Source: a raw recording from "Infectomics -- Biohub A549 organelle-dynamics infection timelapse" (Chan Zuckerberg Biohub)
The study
Live human A549 lung adenocarcinoma cells carrying fluorescent reporters were filmed on Mantis, a correlative label-free and light-sheet fluorescence microscope, under three conditions: uninfected (well B2), dengue virus at MOI 5 (B3) and Zika virus at MOI 5 (B4), with 81 fields each.

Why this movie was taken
It is one field of the dengue well, part of a systematic collection, not chosen for what it shows; it may be uneventful. Left: fluorescence, green = CAAX-mScarlet (plasma membrane), magenta = H2B-IFP (nucleus). Right: label-free phase of the same field, one plane. There are 11 frames, 120 min apart, from 5 to 25 h after infection (taking the archive's 'hours post perturbation' as the first frame); 0.260 µm per pixel. Fluorescence is a projection that may not span the whole cell depth, reduced in size and shown at gamma 0.7 with fixed contrast; the brightest parts can saturate. Bleaching, drift and focus are uncorrected. No channel reports which cells are infected. Fields of one well can overlap, so they are not independent replicates.

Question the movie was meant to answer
How, if at all, do the shape, membrane, nuclei and number of cells in a dengue-exposed culture change over this period, compared with uninfected and Zika-exposed wells?

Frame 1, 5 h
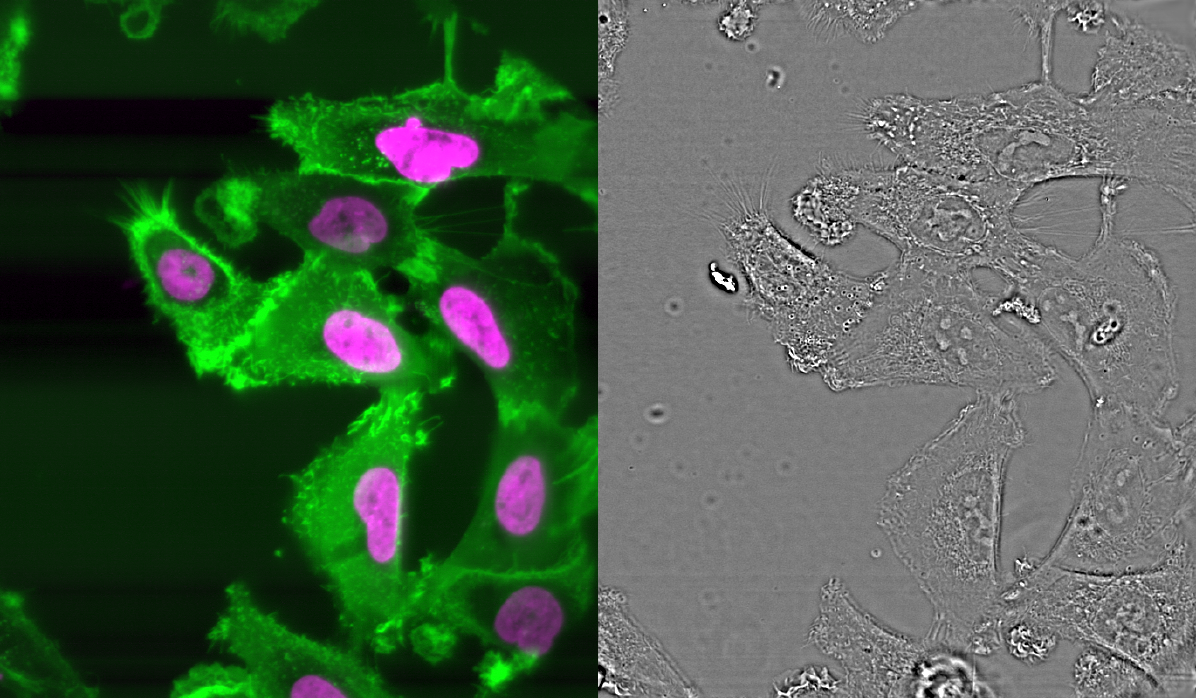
These A549 cells, an epithelial line from a lung adenocarcinoma, are spread and attached in a loose, subconfluent patch where they can still crawl and divide. CAAX-mScarlet is anchored by a lipid tail to the inner face of the plasma membrane, so it outlines ruffles, filopodia and contacts; H2B-IFP sits in chromatin and reports nuclear shape, division and condensation. Dengue is known to enter by endocytosis, fuse from acidified endosomes and replicate its RNA on remodelled ER membranes, with most progeny usually released many hours later. The experiment asks whether that load changes cell shape, adhesion, nuclei or survival.

At 5 h the cells look largely healthy. Most nuclei are smooth interphase ovals with nucleoli visible in phase, and none is clearly mitotic or pyknotic. Filopodia or retraction fibres fan from the cell at the patch's free edge, and thin strands bridge neighbours, consistent with active adhesion and movement. One upper cell has a large, lobed, very H2B-bright nucleus with a small bud, plus membrane-marker puncta beside it, probably endosomal; such aneuploid nuclei are common in A549. Granular rounded bodies without H2B may be blebs or debris. At MOI 5 most cells could be infected, but nothing here identifies which.

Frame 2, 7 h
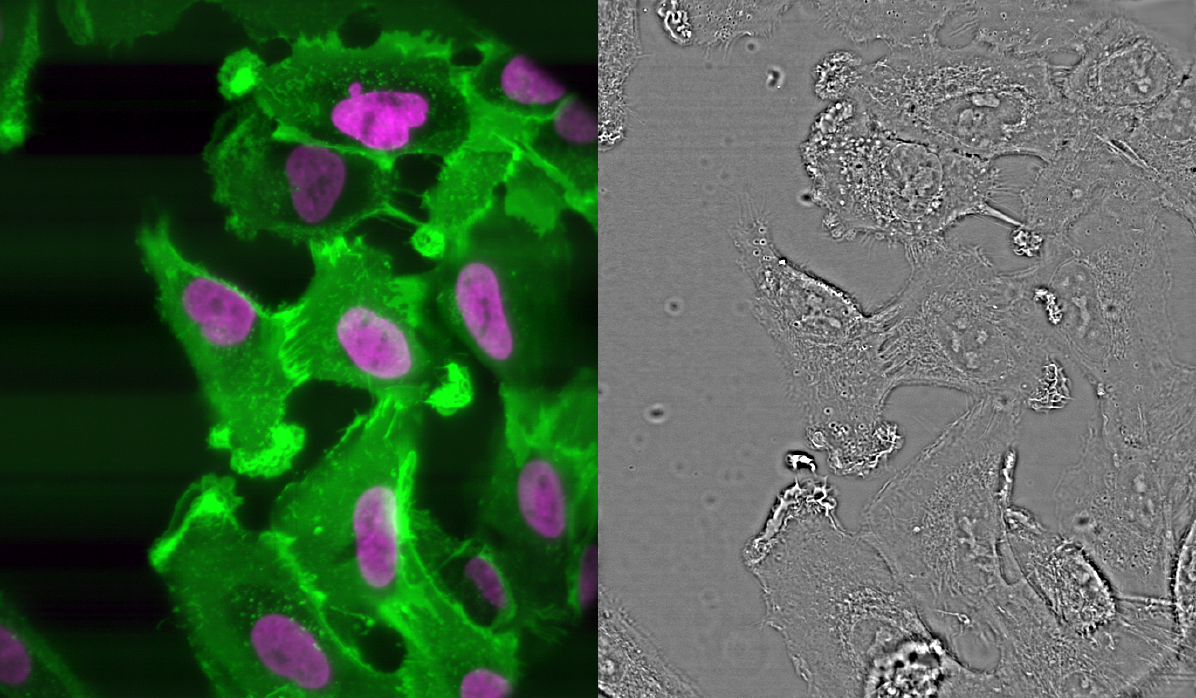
The cells are remodelling their edges and crawling, with no sign yet of a virus-induced collapse. The free-edge cell has stretched into a polarised form: its fan of fibres has narrowed to a tapered end, while the opposite end carries a thick, folded CAAX-rich ruffle, probably built by actin polymerisation. It is still joined to its neighbour, but their contact has become a comb of membrane strands, which suggests adhesions held under tension as the cells pull. From below, another cell has advanced into open space behind a similar ruffle.

The dim-H2B cell near the top has spread a broad, granular margin where a rounded body sat at 5 h, so that body was more likely its ruffling edge than debris.

Nuclei newly in view at the margin probably arrived by migration; no mitosis is visible. The lobed nucleus keeps its bud, and H2B dims in several nuclei without condensation, so bleaching or focus is likelier than chromatin damage. Motility this vigorous is usual for A549 and does not identify infection.

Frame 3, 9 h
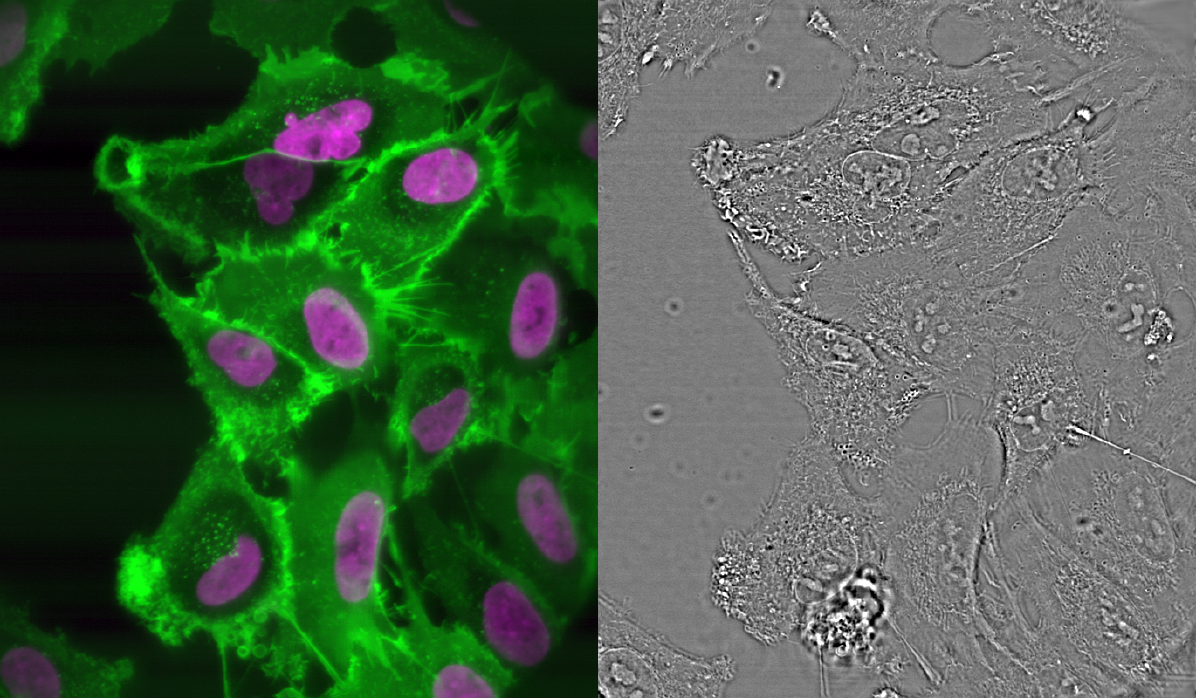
The patch is tightening as its cells crawl together and rebuild contacts, with no death or division visible. The comb of strands between the free-edge cell and its neighbour has become a nearly continuous border, probably as adhesions matured between the two membranes. The lower cell has moved up to meet the free-edge cell, while its CAAX-rich ruffle now faces open space. A smaller, granular cell has entered the gap beside them, probably the one from lower in the patch. The upper pair overlap more and reach outward to a ring-like ruffle.

The lower cell's oval nucleus is now kidney-shaped, with CAAX puncta clustered at its concave side, facing the ruffle. Recycling endosomes around a centrosome could account for this arrangement in a polarised migrating cell. In other work, perinuclear flavivirus replication compartments also indent nuclei, most notably in Zika infection, but one dent at 9 h cannot identify infection. Its H2B shows no condensation.

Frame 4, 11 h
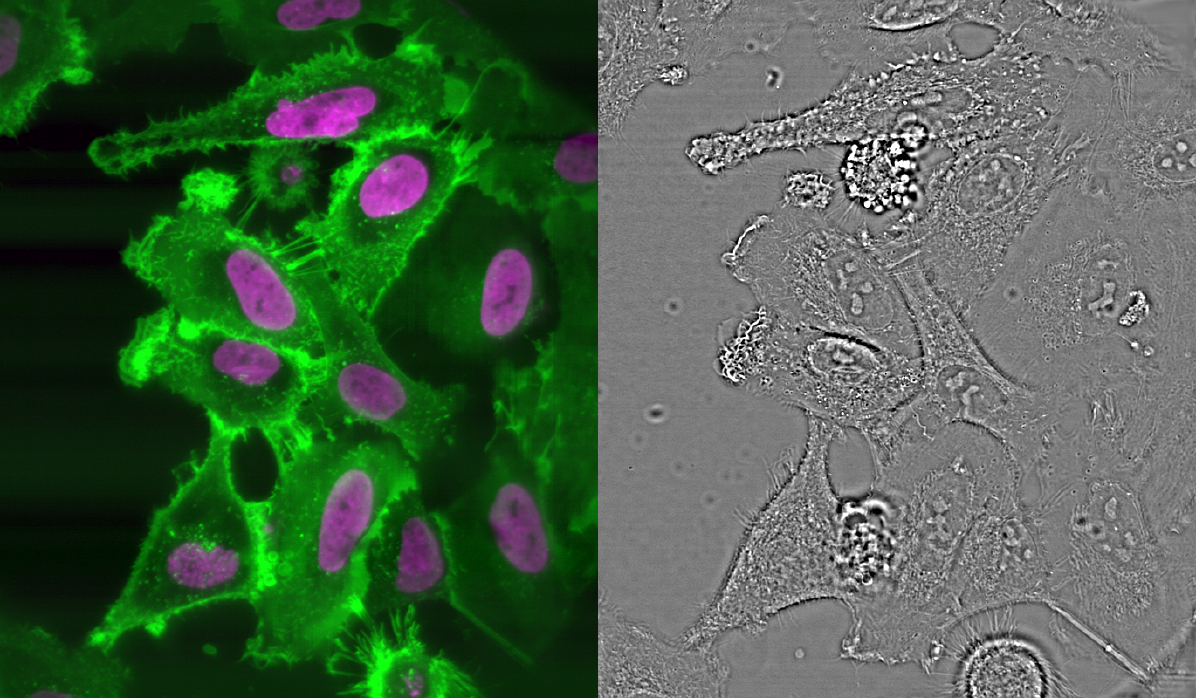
The first clear death occurs in this interval: the dim-H2B cell beneath the lobed-nucleus cell has collapsed. Its broad margin has shrunk to a small, refractile, blebbed body in phase, tethered by thin strands, and its bilobed nucleus is reduced to a small H2B remnant. Blebbing and nuclear shrinkage fit apoptosis, though no caspase or permeability marker confirms it. Dengue could be the cause, but so could its already abnormal nucleus; uninfected A549 cultures also lose occasional cells.

At the lower border, another cell has rounded smoothly, leaving radiating retraction fibres. That suggests mitotic rounding more than blebbing death, but its chromosomes are not resolved well enough to tell.

The survivors remain motile. The lobed-nucleus cell has drawn out into a narrow spindle, while two free-edge cells push CAAX-rich ruffles into open space. The lower cell has lost its ruffle and become triangular, and its nuclear dent is shallower, favouring transient deformation over a fixed viral indentation.

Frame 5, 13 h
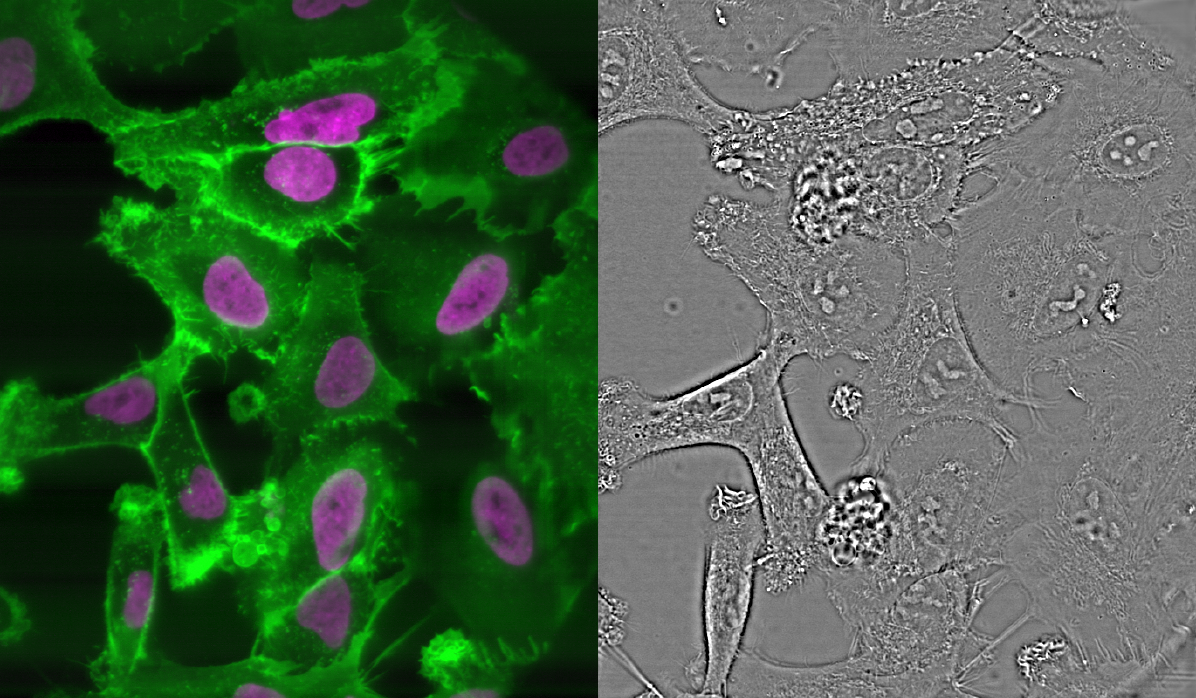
The patch is rearranging again: cells give up some contacts and make others, with no new death visible. The lower free-edge cell has probably swung outward into open space as a long spindle, pulling away from its central neighbour and opening a gap. It keeps a shared border with the formerly triangular cell, which has crawled upward. That cell's nucleus is notched again, with CAAX puncta gathered at the notch. This recurrence fits a centrosome-endosome cluster moving with a migrating cell, though a viral compartment is not excluded.

Above, the oval-nucleus cell has pressed against the lobed-nucleus cell along a thin, continuous CAAX border, and a neighbour has spread to meet the latter's tapered end. The dead cell's refractile body now lies over the oval-nucleus cell, without a clear H2B remnant; chromatin breakdown or lifting out of the projection could explain that.

The rounded lower cell is gone from view. Two nuclei now flank its position at the frame edge, but division cannot be confirmed across two hours.

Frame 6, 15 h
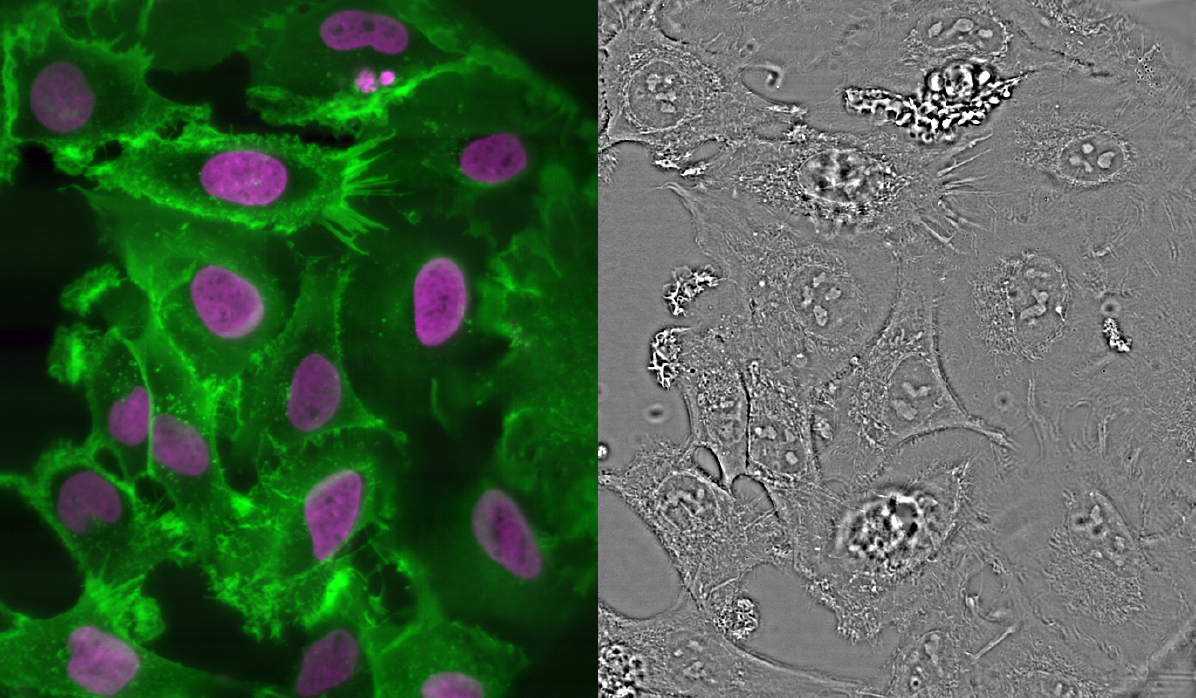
The lobed-nucleus cell has probably died, the second clear death. Its large nucleus and spindle-shaped body are gone; nearby, a refractile, blebbed body trails a CAAX-rich remnant and contains compact, very bright H2B balls. This condensed, fragmented chromatin fits apoptosis, although the two-hour gap prevents certain tracking. Dengue may have contributed, but this nucleus was already abnormal at 5 h, like that of the first cell to die.

The oval-nucleus cell has lost that contact and stretched away, leaving thick retraction fibres behind, and probably still carries the first dead cell's remains over its nucleus. A second, older blebbed body has changed hands. The formerly triangular cell carried it from the first frames; at 11 and 13 h it lay between that cell and its inner neighbour, and it now sits over the neighbour's nucleus. Living cells may be passing or engulfing a corpse; both carriers keep intact H2B.

At the free edge, a slender cell that had entered from below by 13 h has spread, and the two cells above share a straight border. CAAX puncta lie on the upper side of both their nuclei, strengthening the case for polarised endosomes, though viral remodelling remains possible.

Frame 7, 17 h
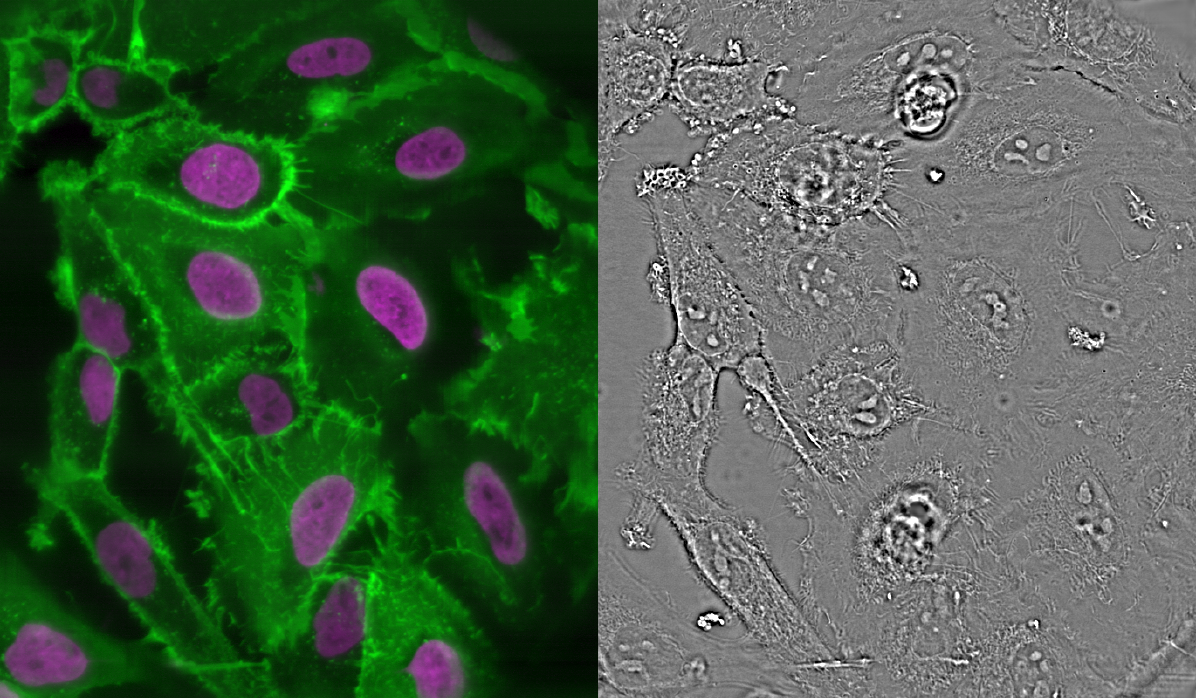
The upper-left cell has probably divided. At 15 h it held one large nucleus; now two compact, adjoining cells hold smaller, dimmer nuclei of similar size, as expected for daughters sharing chromatin. Mitosis itself fell between frames, so a neighbour moving in remains possible. If it was a division, this cell at least was still cycling in the dengue-exposed well.

The free-edge cells have realigned into an end-to-end chain, keeping narrow contacts while a gap opens on their inner side. The lowest has stretched into a spindle and its notched nucleus is almost smooth, again favouring reversible deformation. The small central cell has contracted and its nuclear envelope looks folded, probably from lost spreading tension, while its lower neighbour extends a broad CAAX-rich sheet toward it.

No new death is visible. The dead cell is now a compact refractile body without its bright H2B balls, consistent with chromatin breakdown or detachment. Debris persists over two intact nuclei, supporting attachment or engulfment.

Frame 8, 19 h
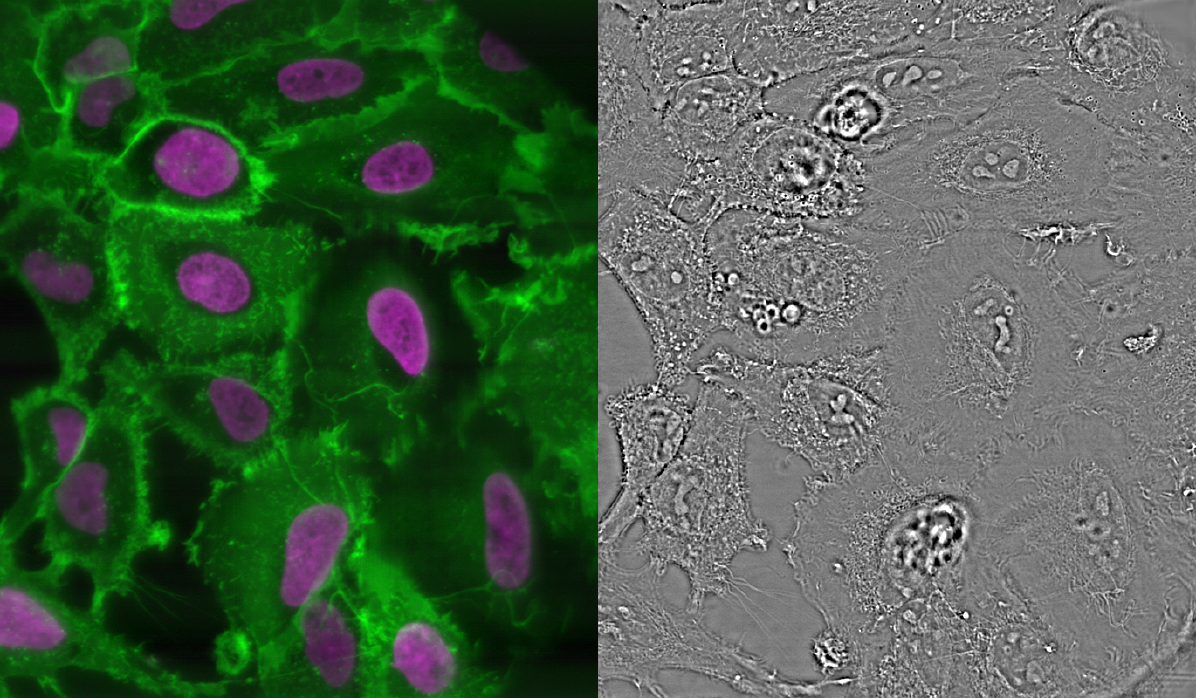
The free-edge chain has broken up as its cells exchange partners, with no new death or mitosis visible. The top cell has crawled up to the probable daughters and spread, leaving only a thin link below, and has reeled in the long tail it still had anchored on the chain's inner side at 17 h. The other two have slid together into an overlapping pair. The top cell's nucleus is now kidney-shaped, with CAAX puncta at its concave side. Seeing this again in a motile cell fits a migrating endosome cluster, though viral remodelling is not excluded.

The cell beneath the oval-nucleus cell stays spread, and its surface bears short, curved CAAX ridges, probably microridges or microvilli holding spare membrane. Refractile vesicles in phase at its lower margin could be vacuoles or captured debris. The central cell has respread and its nucleus has smoothed, supporting reversible folding under low tension.

The probable daughters have flattened but remain adjacent, strengthening the division reading. Both debris-bearing cells keep intact H2B, so that burden is not promptly lethal.

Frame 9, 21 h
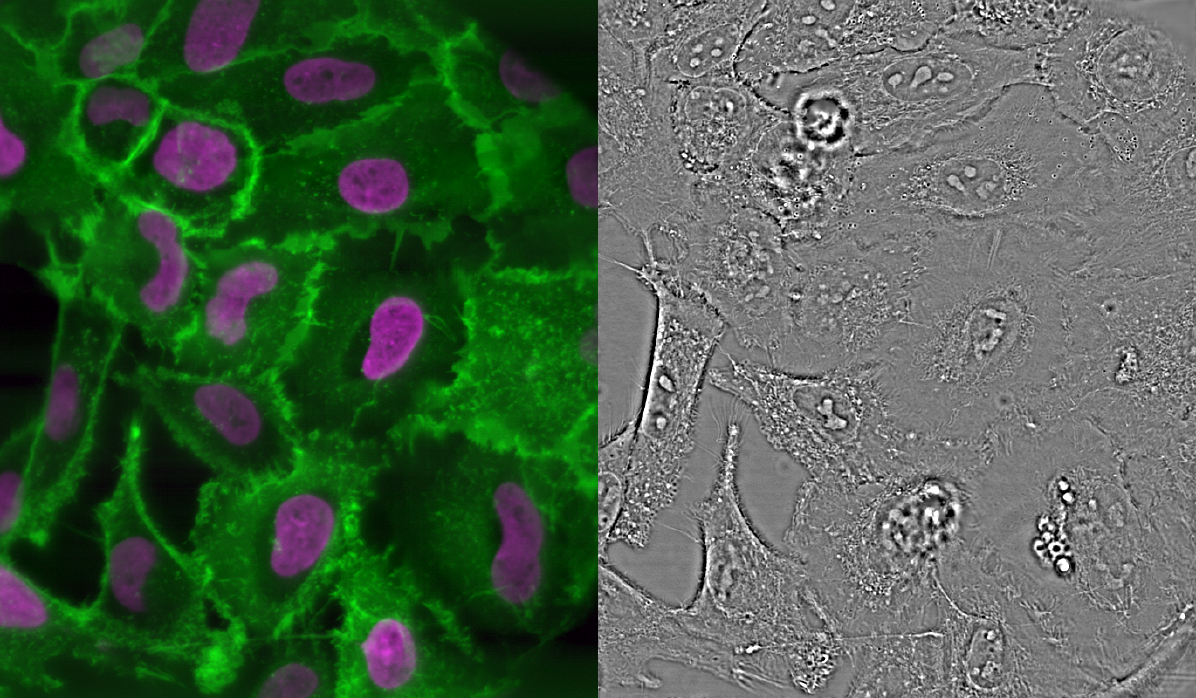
A cell has probably divided in this interval: the spread cell beneath the debris-bearing upper cell. At 19 h it held one oval nucleus; now two similar, bent nuclei lie side by side in its territory with a new CAAX border between them. Their convex sides face each other and their concave sides point outward, as expected when daughter nuclei re-form around separated spindle poles. Mitosis itself fell between frames. Each nucleus is already as large as the mother's (about 255 and 265 against 250 µm²), and together they carry about 1.7 times its H2B signal, more than a simple split predicts; chromatin missing from the mother's projection could explain this. No neighbour visible at 19 h matches the extra nucleus, so division remains the best reading. Cell cycling probably continues in the dengue-exposed well, without showing whether this cell was infected.

The top free-edge cell, probably followed by its paired nucleoli, has slid down as a spindle and its nucleus is no longer kidney-shaped, again favouring reversible bending. The overlapping pair has separated, the lower member trailing a long retraction tail. One upper-left probable daughter has contracted inside a thick CAAX rim, its nucleus crescent-shaped but not condensed. No new death is visible.

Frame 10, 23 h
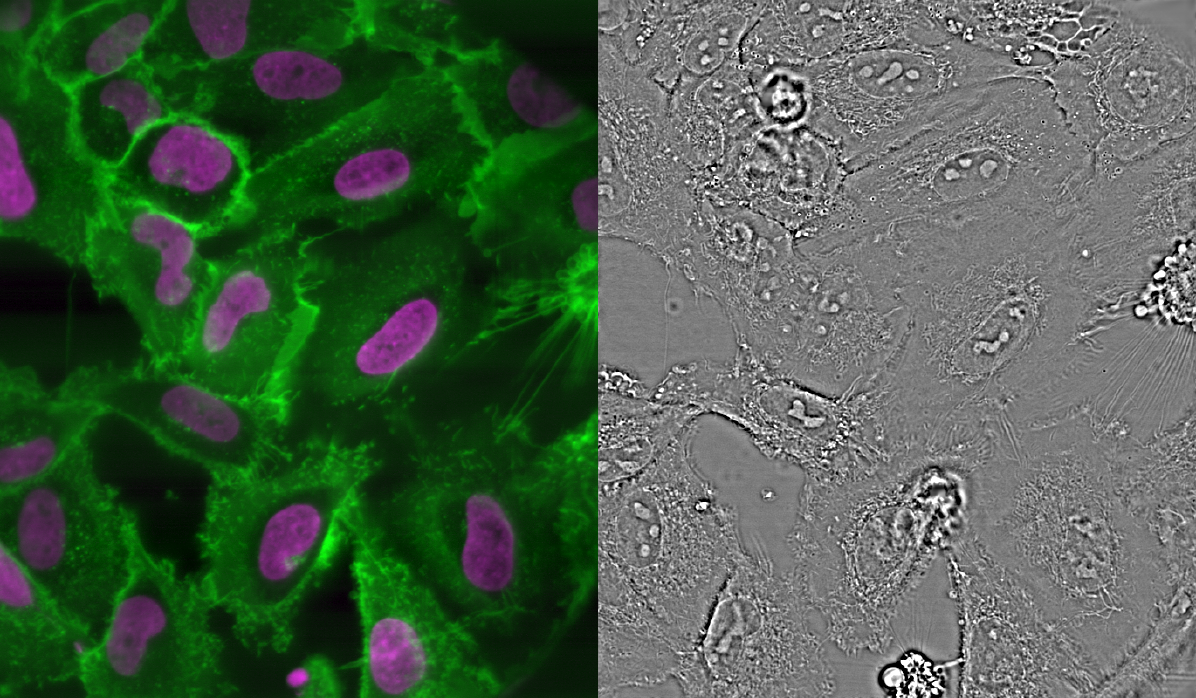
A third death has very probably occurred, and another cell has abruptly let go of the substrate. At the lower border, a blebbed, refractile body now contains a small, very bright H2B ball. The dim nucleus seen there at 21 h is gone, so that cell probably condensed its chromatin by apoptosis, though tracking is uncertain.

At the right edge, the broad CAAX-rich cell has contracted into a lumpy body, leaving long, straight retraction fibres anchored where its margin had been. Its blebs favour death, but its chromatin is not visible, so mitotic rounding remains possible. Dengue could contribute to this late loss; this field alone cannot show it.

The survivors keep moving. The lower free-edge cell has reabsorbed its tail and spread, while a gap opens above the chain. The two probable daughters remain adjacent with bent, uncondensed nuclei. The lower-right cell has lost its refractile vesicles, by detachment or digestion, and its nucleus has shortened without condensing, suggesting those vesicles were captured debris rather than its own breakdown.

